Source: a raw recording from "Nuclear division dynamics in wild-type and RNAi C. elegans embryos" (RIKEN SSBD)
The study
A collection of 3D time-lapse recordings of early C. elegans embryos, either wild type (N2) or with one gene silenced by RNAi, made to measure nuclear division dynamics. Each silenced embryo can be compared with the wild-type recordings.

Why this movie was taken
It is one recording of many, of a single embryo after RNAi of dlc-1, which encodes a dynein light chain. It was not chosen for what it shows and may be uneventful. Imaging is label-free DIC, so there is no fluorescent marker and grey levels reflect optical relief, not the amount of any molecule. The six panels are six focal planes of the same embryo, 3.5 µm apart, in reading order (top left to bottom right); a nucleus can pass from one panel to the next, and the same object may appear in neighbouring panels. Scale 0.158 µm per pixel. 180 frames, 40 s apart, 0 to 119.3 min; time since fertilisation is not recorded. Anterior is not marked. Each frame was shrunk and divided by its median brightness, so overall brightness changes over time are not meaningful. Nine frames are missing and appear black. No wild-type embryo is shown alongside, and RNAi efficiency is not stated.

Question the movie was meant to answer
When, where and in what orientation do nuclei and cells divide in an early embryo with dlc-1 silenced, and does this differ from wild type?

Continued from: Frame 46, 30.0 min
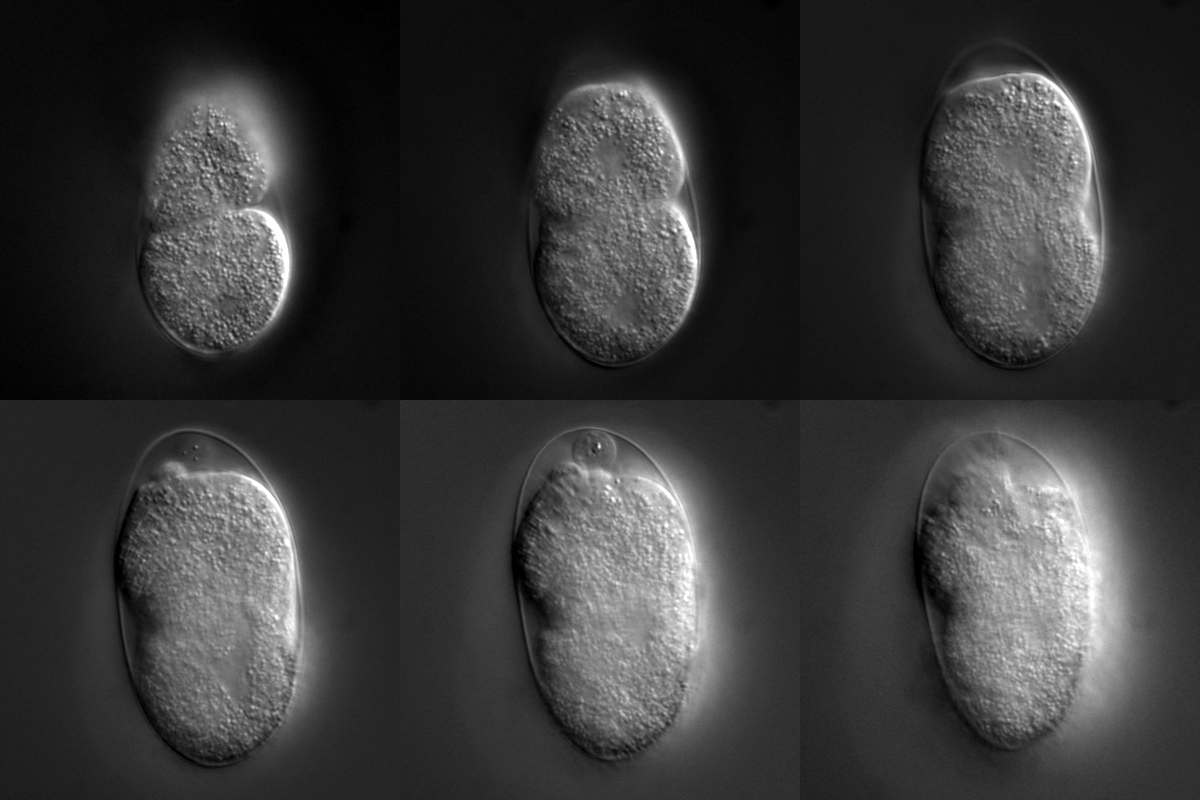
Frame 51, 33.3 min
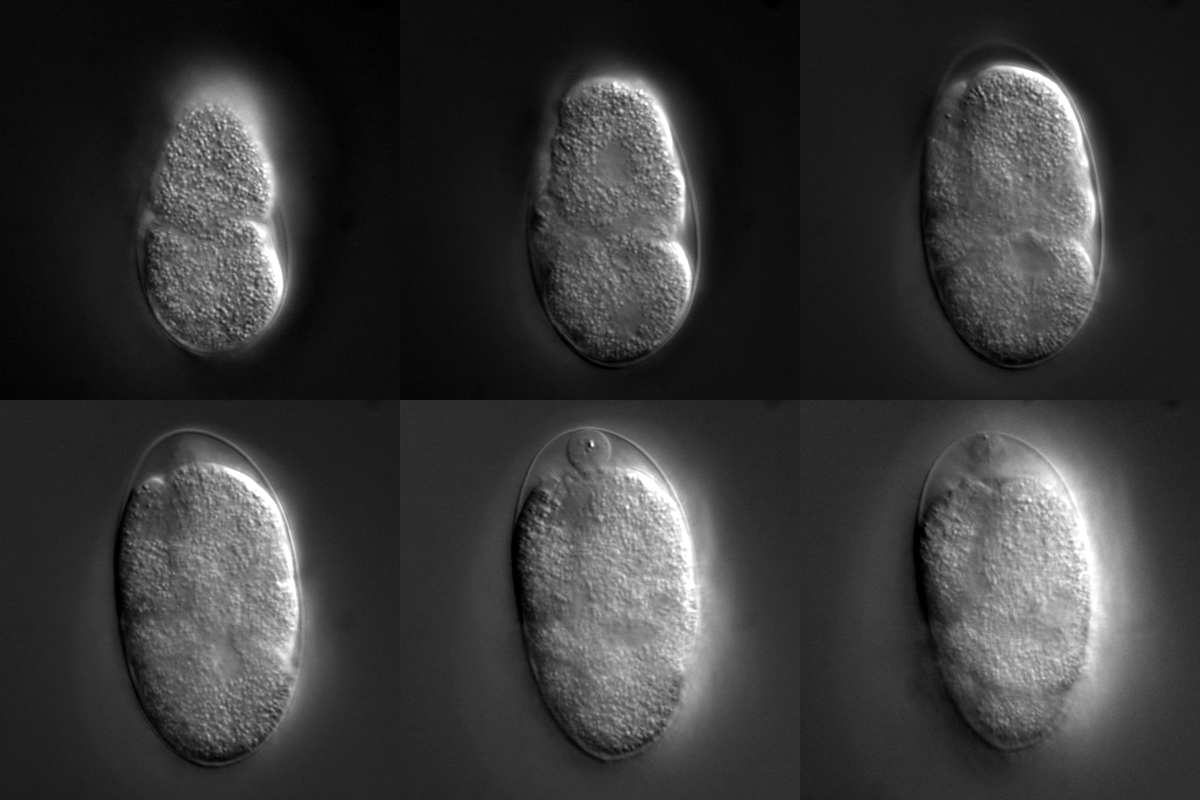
The embryo extends its second furrow, but only through part of its depth, and the deeper cortex is already relaxing. From 30.0 to 31.3 min the ingression spreads from the uppermost plane across the next and into the third, with a granule-poor band along it. By 32.0 min both flanks of the third plane are indented. The deeper planes gain shallow notches, but these largely flatten by 33.3 min over continuous cytoplasm. The upper clefts persist, with their indentations partly filled. The two halves are therefore probably still connected below, and the falling contractility of mitotic exit may again outpace closure.

The anterior half keeps its smooth patch, which becomes rounder and better defined; the posterior patch is less distinct. Because the anterior patch is continuous with the yolk-free area that moved there as the spindle elongated, it may still be an aster rather than a nucleus re-forming. Another smooth area beside the furrow in the third plane could be a nucleus or yolk-free cytoplasm. Granular cytoplasm also bulges along one anterior flank, bordered in the deeper planes by a pale lengthwise band, perhaps a fold or a secondary furrow. If these patches become nuclei, chromatin was distributed more widely than in the first mitosis.

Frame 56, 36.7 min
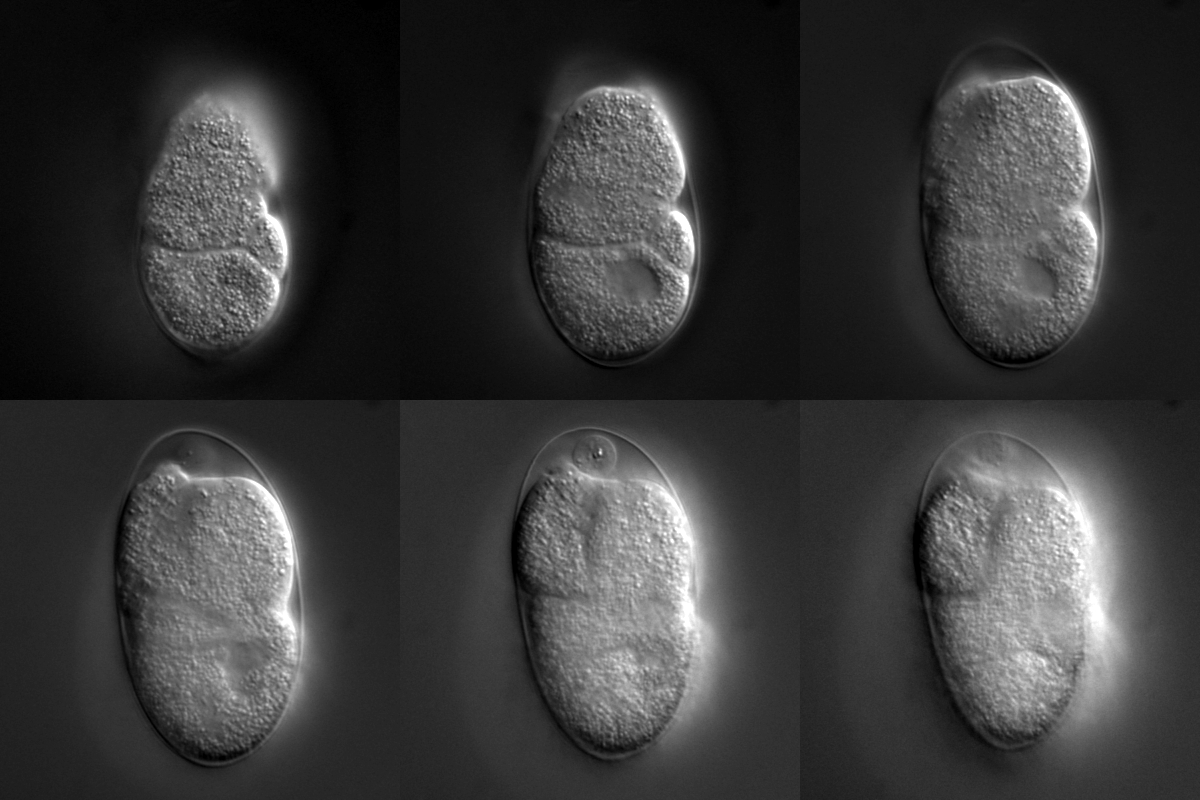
The embryo is keeping part of its second cleavage as it leaves mitosis. About 13 min after the nuclei lost their outlines, when the first furrow was already regressing, the upper partition instead sharpens into a thin, continuous boundary. This suggests stabilised membrane, perhaps because this spindle placed a midzone beneath the furrow. In the middle planes the boundary is only a faint granule-poor band, so complete separation remains unproven.

A nucleus re-forms just posterior to the partition. The smooth area seen there at 33.3 min becomes a sharply bounded disc by 35.3 min, then spans several planes, confirming it as a nucleus rather than yolk-free cytoplasm. The anterior patch instead shifts toward the partition and blurs, so its nuclear identity is less secure; it may have left focus.

Other furrows subdivide the surface. The lengthwise cleft below the polar body deepens, setting off an anterior flank lobe and favouring a secondary furrow over a fold. A second lobe bulges beside the main partition, while a deep posterior notch fades. Excess asters could specify these sites.

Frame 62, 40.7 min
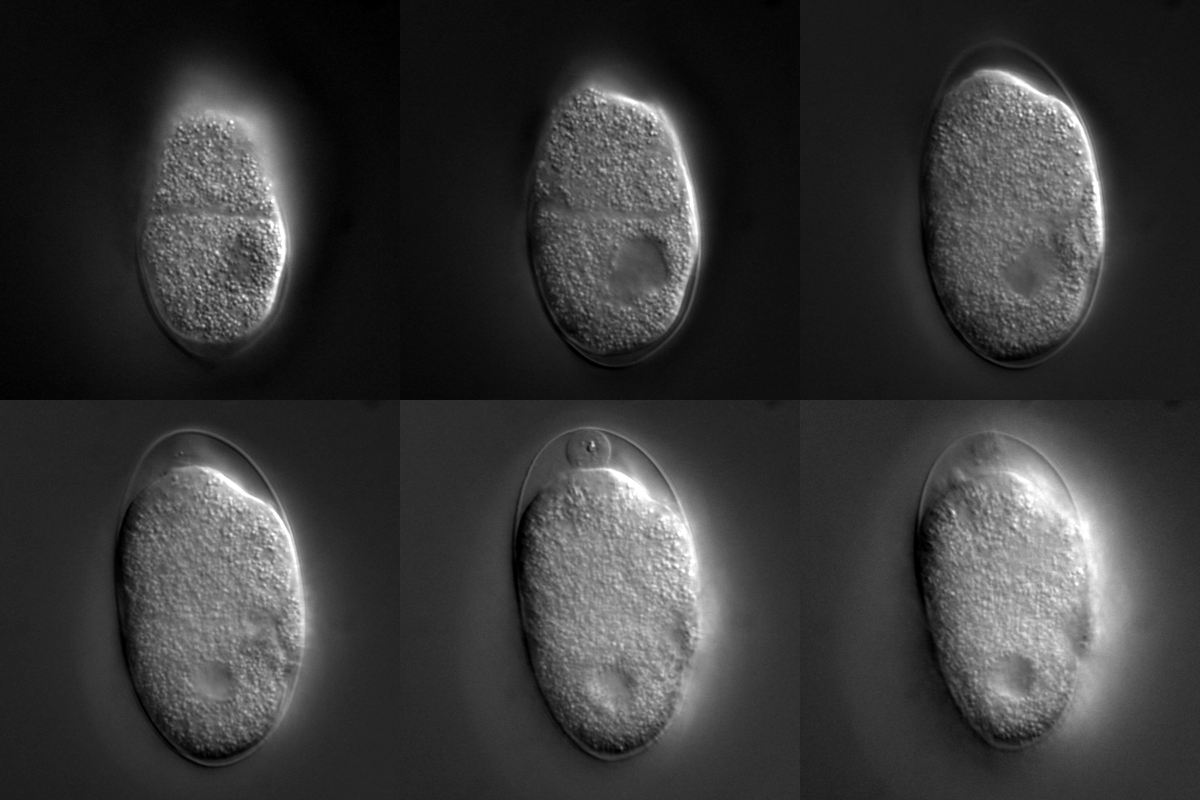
The embryo is losing most of its second cleavage and returning to one multinucleate cell. The deep anterior lobe goes first: its lengthwise cleft is still sharp at 37.3 min, faint at 38.0 and gone by 39.3. The lobe beside the main partition flattens next, and by 40.7 min granular cytoplasm is continuous through the middle and deeper planes. Only a granule-poor band remains in the two upper planes, now straighter and farther forward, so my suggestion of a stabilised membrane looks too strong. Falling interphase contractility probably lets these incomplete furrows reopen.

The large nucleus in the upper planes enlarges, while smooth discs in the deeper planes become sharper. In the deepest plane a smooth area beside the flank at 38.0 min gives way to a disc nearer the posterior end, probably a nucleus displaced as the furrows relax. At least two nuclei are therefore present, all posterior. No anterior nucleus is clear, which weakens my idea that this mitosis spread chromatin into both halves.

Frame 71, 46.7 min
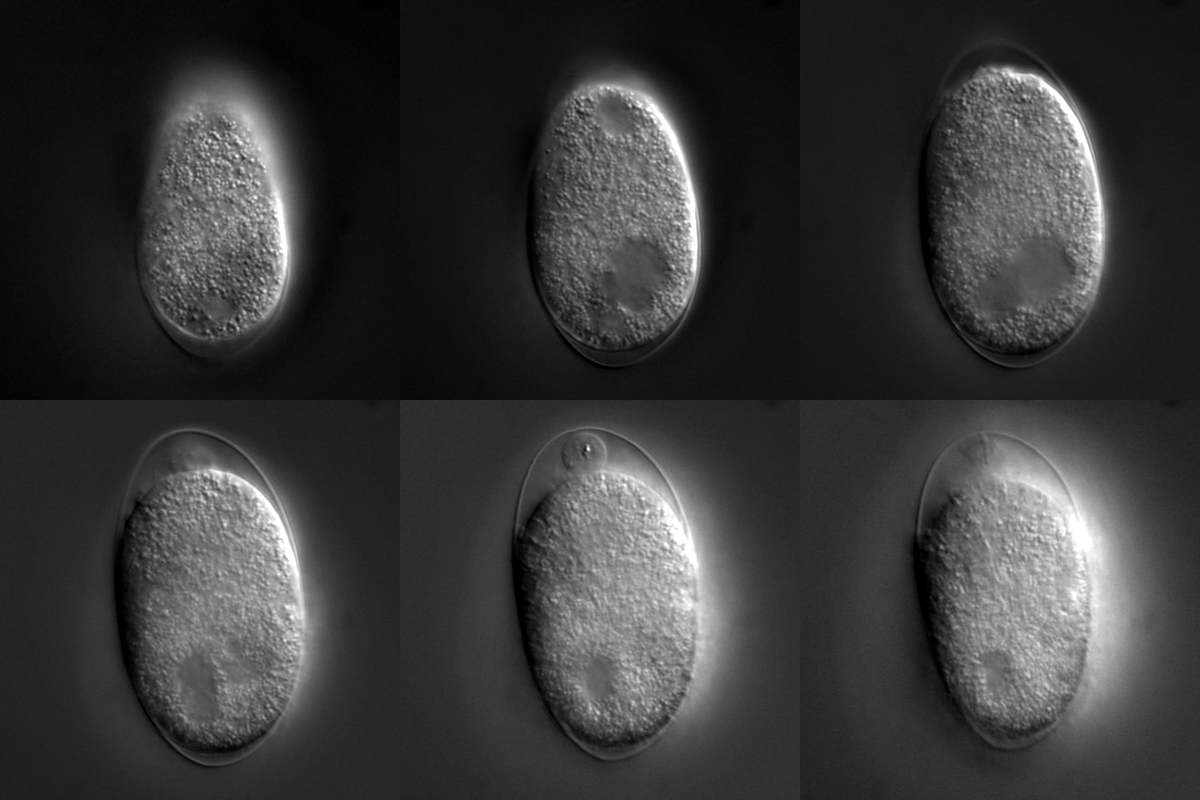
The embryo becomes a smooth, single multinucleate cell again, then apparently enters a third mitosis. The granule-poor band in the upper planes fades by 44.0 to 44.7 min, so the second cleavage has failed too. The oblique anterior surface rounds off and the flank folds flatten, much as the cell smoothed before the second mitosis, probably as cortical tension evens out.

The posterior nuclei swell and stay well bounded until about 45.3 min. By 46.7 min they become irregular and blurred across several planes, and a broad yolk-free area joins neighbouring clear regions in the third plane. Envelope breakdown is the likely cause, about 23 min after the last, although nuclei pressing together or growing asters could contribute.

A round smooth area also emerges near the anterior tip in the second plane at 46.0 to 46.7 min, and a smaller one lies near the posterior surface in the uppermost plane. Their appearance just as the nuclei lose their outlines fits asters maturing at mitotic entry, with centrosomes lying apart from the nuclei, better than nuclei moving into focus. DIC cannot yet decide.

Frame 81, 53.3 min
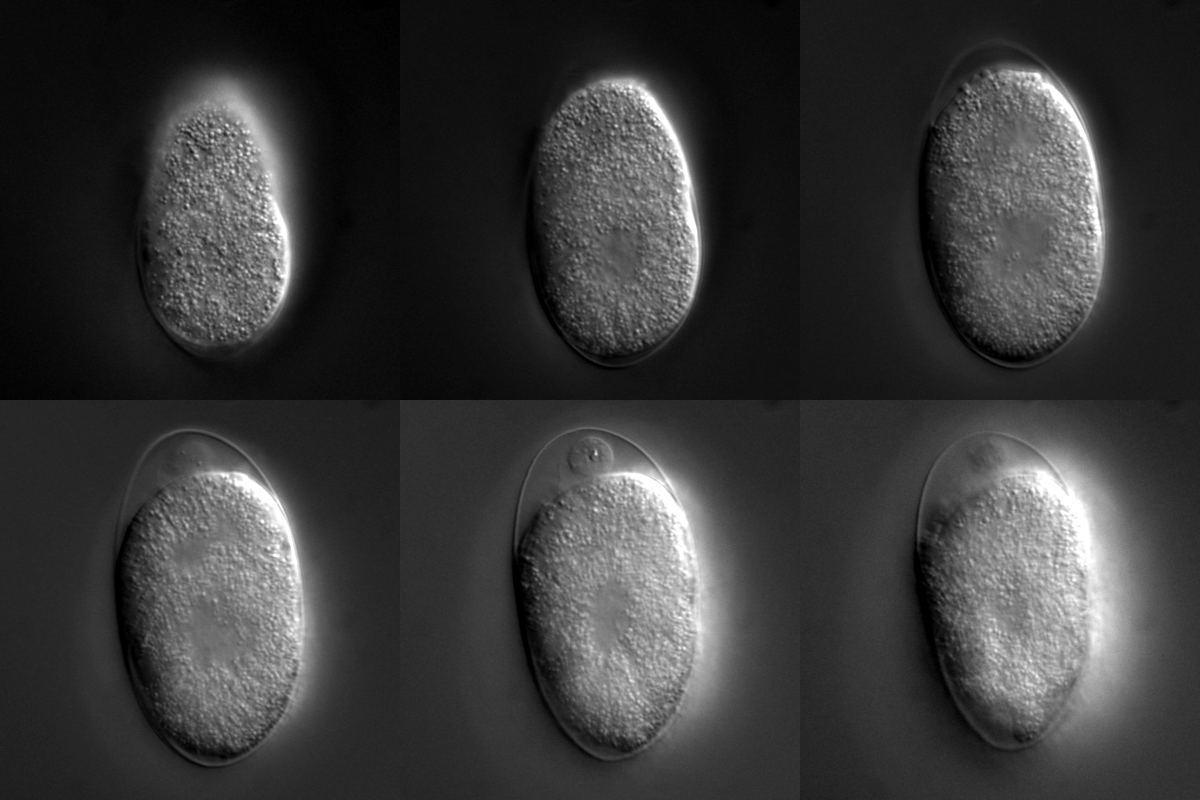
The embryo carries its third mitosis forward as one shared cytoplasm, and its mitotic apparatus again moves inward. The posterior nuclei shrink into ragged smooth patches between 46.7 and 50.0 min, which supports envelope breakdown over nuclei merely pressing together. By 51.3 to 52.0 min a broad yolk-free region lies farther forward in the middle planes, and by 53.3 min it is near mid-cell, with yolk granules in rough radial rows around it in the fifth plane. Long astral microtubules probably organise those rows. Residual dynein could centre the asters, and cytoplasmic flow driven by myosin, known to move centrosomes late in mitosis when dynein is depleted (PMC10627822), could contribute. This repeats the second mitosis, so centring seems to improve once the cell is mitotic.

The smooth area near the anterior tip behaves differently from the nuclei. It keeps enlarging after they break down, sinks from the second plane into the third and fourth by about 50 to 52 min, and stays in the anterior quarter or so of the cell. A nucleus in shared cytoplasm should have broken down with the others, so this is probably a separate aster, still growing in mitosis.

By 53.3 min one flank dents in the two upper planes, about six minutes after breakdown, probably starting a third furrow.

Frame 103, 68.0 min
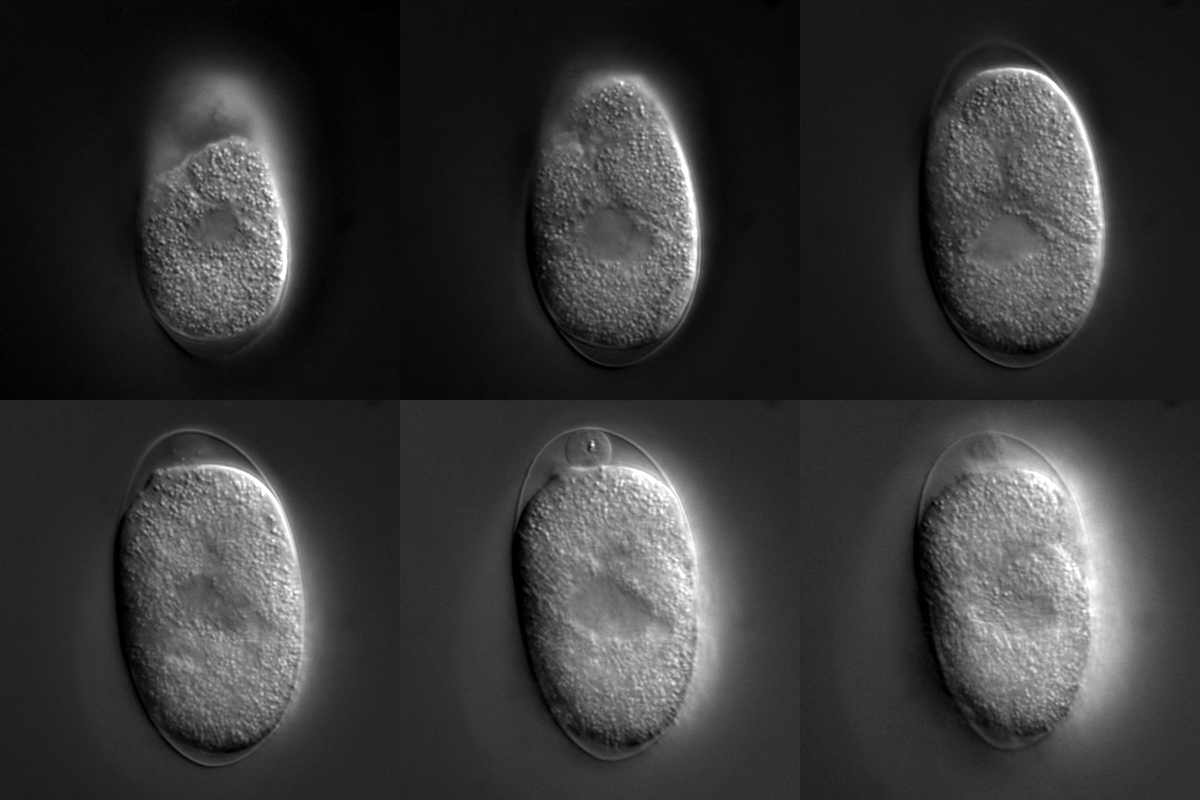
The embryo returns to interphase after losing most of its third cleavage, now with its nuclei near mid-cell. By 56.0 min furrows indent both flanks in the upper planes and almost cross the uppermost one, while shallower folds ruffle the deeper flanks and anterior surface, as if several asters signal to the cortex at once. Most relax by 60.6 to 63.3 min, though a posterior flank cleft lingers in the deepest plane at 60.6 min.

Smooth nuclear areas re-form by 60.6 min and swell to 68.0 min, one across the three upper planes and apparently another, farther forward, in the fourth and fifth. They are large and irregular, perhaps from chromosome sets enclosed together and growing ploidy. Their position suggests that the centred mitotic apparatus left chromatin there, unlike the earlier posterior clusters.

Some partition survives or re-forms. An oblique boundary from the upper nucleus to one flank sharpens in the second and third planes from about 63 min, and another line runs forward from the same nucleus. By 64.6 to 68.0 min the upper anterior surface draws back and notches where coarsely and finely granular cytoplasm adjoin. These are probably retained furrow membranes, but earlier partitions also faded. The nuclei remain bounded.

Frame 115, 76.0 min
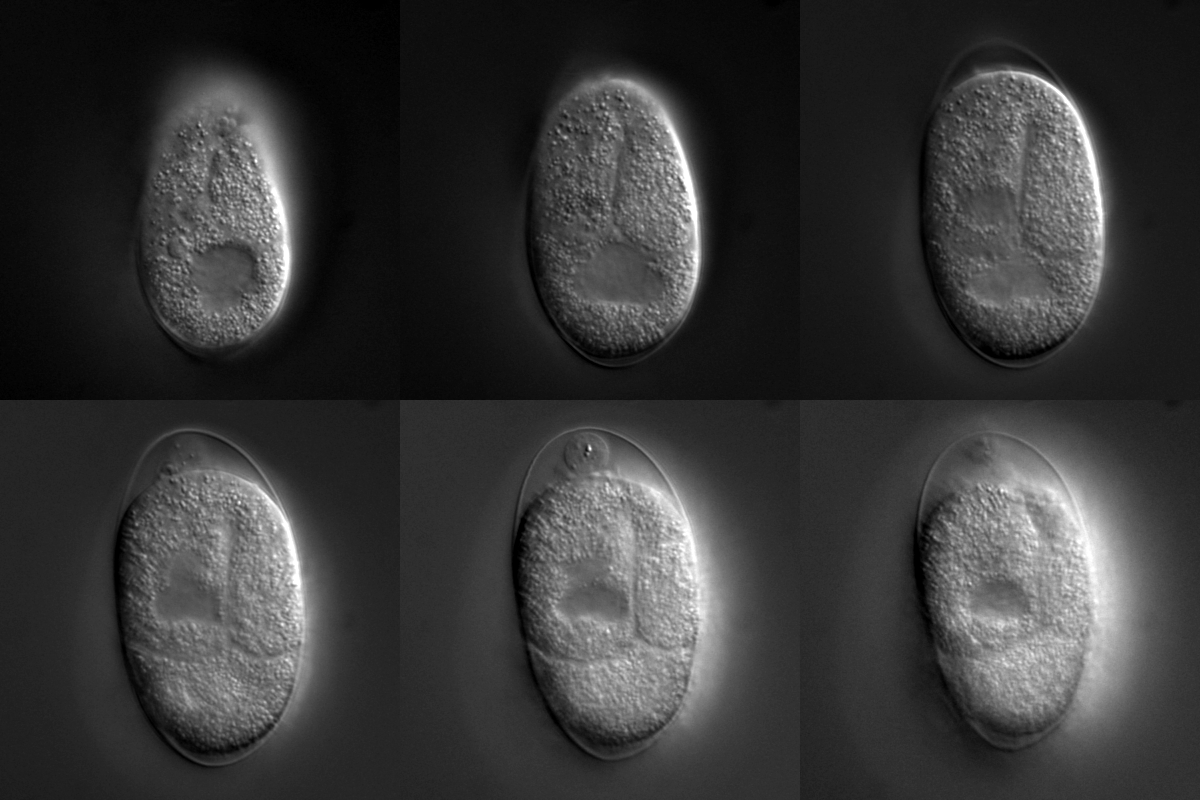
The embryo now appears to be split into at least three compartments. Furrow membrane seems to have survived: the oblique boundary beside the upper nucleus at 68.0 min is joined by a curved transverse one behind the deeper nucleus by about 72.0 min. By 74.6 to 76.0 min a straight lengthwise boundary runs down the anterior half through most planes. Its straightness suggests two cell surfaces pressed together, though DIC cannot exclude cytoplasmic bridges.

The boundaries sort the nuclei. One large nucleus moves posteriorly in the upper planes, while the other becomes more compact in the deeper planes on one side of the lengthwise partition. The opposite anterior flank shows no clear nucleus, so it may be anucleate, as misplaced asters could produce. The upper anterior lobe smooths out and that surface re-expands.

Both nuclei remain bounded 29 min after the last apparent breakdown, longer than the earlier 20 to 23 min cycles.

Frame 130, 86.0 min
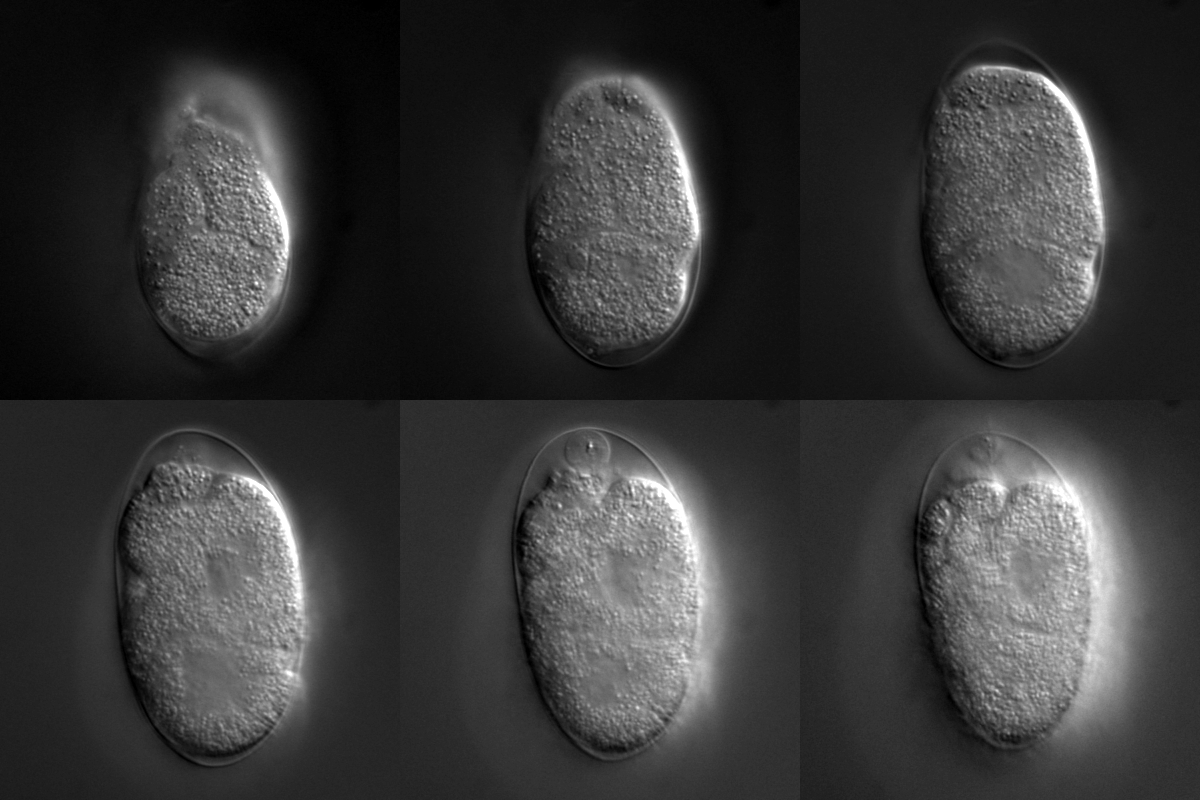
The embryo enters a fourth mitosis, apparently with two compartments at most, so the lengthwise boundary I read at 76.0 min was not a stable cell partition. That boundary recedes from its anterior end between 77.3 and 79.3 min and is largely gone by 82.6, probably because incompletely closed membrane reopens. The transverse boundary lasts better: it straightens in the deeper planes by 84.0 min and stays visible at 86.0, though bridges remain possible.

Both nuclei become ragged from about 77 to 80 min, the deeper anterior one perhaps slightly first, suggesting envelope breakdown on either side of this boundary at nearly the same time. This is about 32 min after the last, so the cycle has lengthened. Yolk-free areas then persist in each part, the anterior one shifting across to the formerly nucleus-free flank, probably as asters reposition the mitotic apparatus.

By 84.0 min the anterior cortex wrinkles; by 86.0 it is cleft below the polar body, and a posterior flank notches near the transverse boundary, as a fourth round of furrowing begins.

